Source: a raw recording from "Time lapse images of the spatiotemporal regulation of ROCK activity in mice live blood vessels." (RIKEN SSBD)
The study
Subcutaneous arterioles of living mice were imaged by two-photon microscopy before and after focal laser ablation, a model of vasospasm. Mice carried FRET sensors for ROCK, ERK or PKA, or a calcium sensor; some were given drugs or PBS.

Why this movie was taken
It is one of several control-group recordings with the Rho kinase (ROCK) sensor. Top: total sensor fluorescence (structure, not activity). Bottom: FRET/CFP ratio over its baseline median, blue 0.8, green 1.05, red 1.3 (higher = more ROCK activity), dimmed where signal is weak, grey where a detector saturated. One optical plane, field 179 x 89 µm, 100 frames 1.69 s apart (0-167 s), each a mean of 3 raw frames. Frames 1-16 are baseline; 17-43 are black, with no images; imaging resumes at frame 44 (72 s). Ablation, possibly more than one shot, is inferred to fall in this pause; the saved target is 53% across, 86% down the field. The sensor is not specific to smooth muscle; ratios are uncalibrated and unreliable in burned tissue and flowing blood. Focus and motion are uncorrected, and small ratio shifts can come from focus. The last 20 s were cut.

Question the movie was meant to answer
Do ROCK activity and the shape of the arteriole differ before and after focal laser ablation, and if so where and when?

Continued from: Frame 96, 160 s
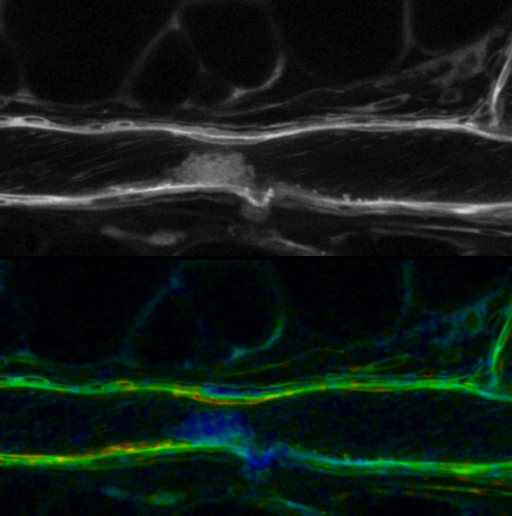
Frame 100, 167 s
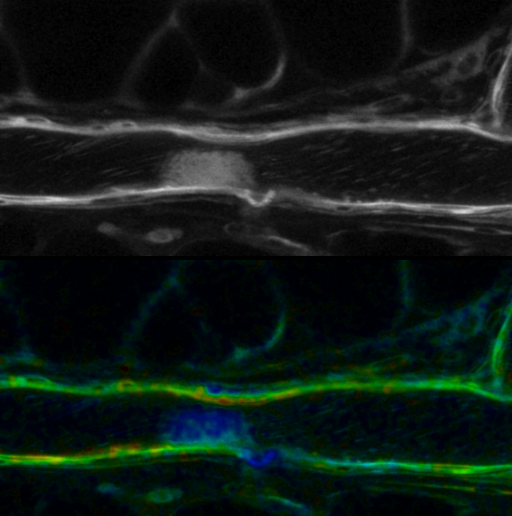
The injured arteriole is still building its clot, probably by platelets adding mainly to the near-side end, while blood keeps passing. In nearly matching planes at 160 and 165 s, the frayed near edge fills into a dense, blunt front, which moves several micrometres farther along by 167 s, but the height stays near 12-13 µm. A gap of about 4 µm remains under the opposite wall, where fast flow may limit growth upward, and streaks continue on both sides. If the piece lost at 144 s shows the flow direction, this growing end is the sheltered downstream side.

Beads beside the clot appear at 162-164 s, then fade as the plane shifts; their wall-like ratio again favours endothelial blebs.

The far segment is back at its resting calibre, and the near segment has almost stopped widening at its far-off end, about 22-23 µm, but it is still some 10% narrow 30-55 µm from the injury and the damaged stretch more so. Dilation has probably nearly levelled off.

Raised ratio persists opposite the injury. Both near walls and the far upper wall still read 4-7% above baseline where calibre has largely returned, so a changed wall shape hardly explains it. The vessel ends the recording reopened with its ROCK sensor ratio modestly raised, not restored; only the far lower wall is close to its starting value.

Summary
This arteriole's calibre reflects blood pressure pushing against circumferential smooth muscle, whose tone depends on calcium-driven myosin phosphorylation and on ROCK restraining myosin phosphatase [PMC5322222]. From 0-25 s the vessel rested, open at 22-24 µm with blood streaks. When imaging resumed at 73 s, it had constricted along the whole visible segment: outer width had fallen from about 30 to 16 µm, inner layers were folded and the lower wall was burned. Constriction held until about 86 s. The far segment reopened from 89 s as a front moving toward the injury. A slit then ran past the damage at 98-100 s and the near segment opened at 101 s, probably as pressure unfolded the lining while tone fell. Streaks suggest flow by 106 s. A probable platelet-rich mass appeared at 118-120 s, lost a lump at 127-130 s, shed most of itself at 144-145 s and regrew from 148 s. By 167 s it was 12-13 µm high with blood passing.

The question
Both shape and ROCK sensor ratio change, but not together. The arteriole is narrow along the whole field at 73-86 s, reopens from 89 s (far side) and 100 s (near side), and by 167 s is at resting calibre on the far side, about 10% narrow 30-55 µm from the injury on the near side, and narrowest at the damage. ROCK ratio in readable outer muscle is at baseline or about 4% below it at 73-77 s, rises while the vessel is still shut, and stands roughly 4-8% above baseline on both near walls and the far upper wall from about 100 s. It remains 4-7% raised at 167 s; the far lower wall barely changes. Neighbouring fat stays within about 3%, but a perivascular cell also rises for a time. Three other control recordings and one of two PBS recordings show a similar delayed rise. Onset of constriction thus precedes any visible ROCK rise, and relaxation proceeds despite it. The inner layer facing the injury is higher still (1.14-1.17 from 86 s), suggesting a local response, though the near lower wall reaches similar values. The rise is small enough that focus or sampled cell type could contribute. Constriction onset fell in the pause, and without an unablated recording the cause is inferred.

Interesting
1. ROCK ratio rises over 20-30 s, after constriction, and outlasts it. Calcium may trigger both contraction and a slower ROCK activation; calcium raises ROCK activity steadily in fibroblasts [PMC11548655]. Moderately sure of the timing, less of the mechanism. Test: image muscle calcium and ROCK together through the ablation, with a phosphorylation-dead sensor and ROCK inhibition.

2. The clot breaks and regrows: at 144 s a large low-ratio body crosses the near lumen as the mound vanishes. This implies flow from the far end to the near end, with growth on the downstream side. Fairly sure of the loss, less of platelets. Test: label platelets and fibrin, and measure flow direction.

3. Opposite the injury, low-ratio outer wall (about 0.87) lies against a raised inner layer, distinct from about 93 s and still present at 167 s. Another control shows the same arrangement, so it is probably not chance. Muscle there may be damaged while neighbouring endothelium activates ROCK. Low confidence in the cause. Test: cell-specific sensors, a viability dye and z-stacks below saturation.

